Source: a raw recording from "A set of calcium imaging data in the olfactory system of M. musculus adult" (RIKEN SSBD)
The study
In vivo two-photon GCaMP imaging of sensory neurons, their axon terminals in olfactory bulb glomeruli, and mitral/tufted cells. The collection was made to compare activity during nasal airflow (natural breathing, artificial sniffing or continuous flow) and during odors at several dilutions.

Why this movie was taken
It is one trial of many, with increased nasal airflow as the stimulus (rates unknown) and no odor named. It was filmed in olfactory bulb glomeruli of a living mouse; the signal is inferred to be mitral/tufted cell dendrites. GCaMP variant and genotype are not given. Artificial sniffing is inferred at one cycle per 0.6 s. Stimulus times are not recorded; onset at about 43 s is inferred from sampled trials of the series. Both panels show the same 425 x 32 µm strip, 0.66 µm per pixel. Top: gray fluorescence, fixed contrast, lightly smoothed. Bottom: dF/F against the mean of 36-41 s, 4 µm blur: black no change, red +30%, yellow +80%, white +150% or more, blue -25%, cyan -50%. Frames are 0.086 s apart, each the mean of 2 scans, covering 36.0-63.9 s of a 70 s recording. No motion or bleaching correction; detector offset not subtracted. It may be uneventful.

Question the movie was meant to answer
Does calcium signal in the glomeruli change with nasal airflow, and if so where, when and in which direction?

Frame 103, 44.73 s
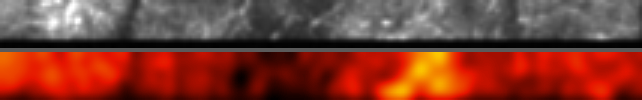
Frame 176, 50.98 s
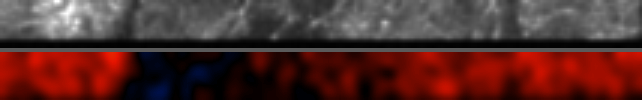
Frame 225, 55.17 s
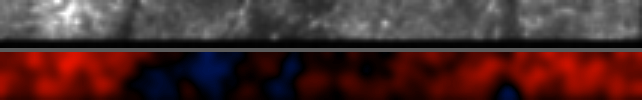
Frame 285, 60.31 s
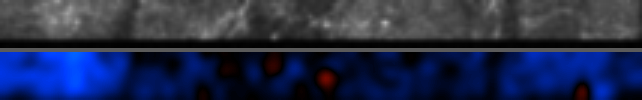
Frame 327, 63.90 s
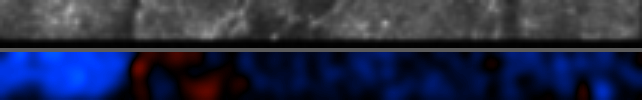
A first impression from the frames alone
Abrupt fall below rest in one glomerulus near the presumed airflow offset, with no recovery in about 7 s and a smaller sniff ripple. Seen: the end glomerulus still pulses above its 36-41 s mean until about 55.8 s. It then drops to about 14% below by 56.2 s and about 23% below by 56.8 s, and ripples between about 12% and 26% below until the end. The far end dips far less and the neighbour stays near its mean. Inference: suppression or sensory fatigue may have built up during airflow and been masked by continuing drive. A glomerulus-specific after-suppression would mean recent airflow resets output gain for seconds. According to my notes, the same glomerulus steps upward near this time in a benzaldehyde trial, so the sign may depend on the stimulus. Baseline drift and a focus step are live alternatives.

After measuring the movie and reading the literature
Smell relay dips below rest after airflow boost
In one recording, a smell-relay unit in a mouse brain fell about 22% below its earlier resting brightness when its response to extra nasal airflow ended and stayed low for about 7 seconds, but this single trial cannot separate fatigue, inhibition, weaker airflow, a sliding baseline or a small focus change.

What cannot be tested comes first. There is one airflow trial, no flow trace, no airflow-free trial and no calcium-independent channel, so the cause of this event is open.

The event itself is clear. In 1 glomerulus of 1 trial, all 11 sniff cycles after 56.8 s lie below all 12 resting cycles (-22.5±1.5% against -1.7±3.1%). The fall takes about a second as the airflow response ends, and the level then stays flat. The sniff ripple drops from 10.3% to 5.8% with nearly the same phase. The first reader's numbers are right.

The event is less private than proposed. The far-right region settles about 10% down and its ripple also shrinks. In 12 of 12 strips with a clear resting ripple, both ripple and mean fall; among 20 other strips, 6 also fall below -5%, though by no more than about 7%. Those 12 strips represent only two regions.

My preferred reading, at about 45%, is that sniff-driven input was weaker after the boost than before it, either because less air was delivered or because sensory input had adapted. Published work supports the premise: low flow reduces mitral/tufted firing in rats, and nostril plugging lowers resting glomerular calcium in mice.

Several measurements go against it. The end glomerulus was already sinking before the stimulus, and that slope extrapolates to -22% at 57 s (-31 to -10). Across strips, the prior slope predicts the dip better than ripple does (rho 0.82 against -0.75). A straight drift fails to predict the flat level or the halved ripple, but a saturating decline could supply much of the depth. In addition, the pattern inside the end glomerulus changes at the drop (r 0.933, contrast 0.189 to 0.150), as a small focus step would give; loss of calcium from the brightest dendrites would do the same. The neighbour keeps its contrast and brightness, and in-plane motion is too small. Inhibition inside the bulb has no direct evidence.

The benzaldehyde trial shows no such drop: the glomerulus rises near 56 s and then decays to about rest. It is a different stimulus, so it is neither repeat nor control.

Averaging, smoothing and gamma could alter the size but not create the drop. The excerpt hides what came before 36 s, where a slow decline might have started, and whether recovery follows 63.9 s. The nearest opened paper is PMC3027679; what remains new is the seconds-long below-rest level after a boost, seen once. The probable source paper and Wu 2017 could not be read. I confirm the observation, leave its cause undecided and rate its novelty modest.

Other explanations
1) Slow decline already under way, unmasked when the response ends: about 25% as main cause, and a likely contributor. For: pre-stimulus slope extrapolates to -22% at 57 s (-31 to -10) and predicts dip size across strips better than ripple does; benzaldehyde trial has a similar resting slope (-0.83±0.40 %/s). Against: straight drift predicts about -30% by 63.6 s while the level is flat, resting ripple shows no decline before onset, and in benzaldehyde the glomerulus is only -3.7% at 63.6 s, on a decaying odor response. A saturating decline is not excluded.
2) Focus step: about 13%. For: equal-length averages show the largest pattern change outside stimulus onset exactly here (consecutive r in the end glomerulus 0.933 against 0.973-0.995 for other steps; far right 0.944), relative contrast there falls from 0.189 to 0.150, and a small spot brightens near x 325. Against: neighbour contrast is kept (0.162 to 0.169) and its r is 0.961; all end-glomerulus pixels fall, bounded by the glomerulus; offset-locked; loss of calcium in the brightest dendrites gives the same contrast change; the odor trial also has large pattern changes with signal.
3) Inhibition within the bulb outlasting airflow: about 12%. For: depth differs by glomerulus. Against: no inhibition measured; ripple falls in separated regions.
4) Detector/laser step, bleaching, lateral motion: about 5%. Dark gap -3%, neighbour -2%; measured 0.5 px shift would change the ROI by 0.2%; bleaching would not be a 1 s fall.

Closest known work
Nearest opened: PMC3027679. Same: deodorized nasal airflow drives mitral/tufted spontaneous activity; low flow lowers firing (41 to 24 Hz), and rhythm locking needs flow. Differs: rat spikes at steady flow levels; the passages read give no level after a boost. What is left as new is only the below-rest level for about 7 s after increased airflow, in 1 glomerulus and 1 trial.
PMC13116878 (opened): nostril plugging lowers resting glomerular calcium ratio to 0.78 of control, reversibly. Differs: awake, tens of minutes, plug rather than the end of a boost.
PMC4585128 (opened): 30 s odor lowers later glomerular odor responses for minutes, attributed to the periphery. Differs: odor, evoked response rather than resting level.
PMC8474650 (opened): rare complex glomerular output after odor, including off activity followed by suppression. Differs: odor.
PMC8059884 (opened): mitral/tufted suppression usually comes with reduced glutamate drive. Differs: during odor.
PMC12506969 (opened): airflow processing in the bulb; no undershoot in passages read. PMC5719977 (opened): adaptation to background odor. PMC7378796 (opened): sniff-locked GCaMP.
PMC6596515 (Wu 2017, airflow in the bulb): could not be opened.

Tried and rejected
Lateral motion: measured shift changes the ROI 0.2%. Global laser/detector step: gap and neighbour hardly change. Saturation: mean 3.2% of ROI pixels just after onset, 0.02% at rest, none after the drop, so it cannot create the drop. Repeated frames: none, smallest frame difference 4.1 gray levels; dropped frames were not tested directly, but ripple frequency and phase run on through the offset. Processing: the 2-scan mean and light smoothing cannot make a 7 s level; the -23% figure does depend on the 36-41 s reference, but ending brightness is below every resting cycle of 36-43.2 s. The excerpt starts at 36 s and stops at 63.9 s, so earlier drift and later recovery are hidden. Undoing gamma is approximate and detector offset is unsubtracted, which affects size, not sign. Not rejected: linear or saturating baseline decline, and a small axial shift; the focus test partly went against calcium.

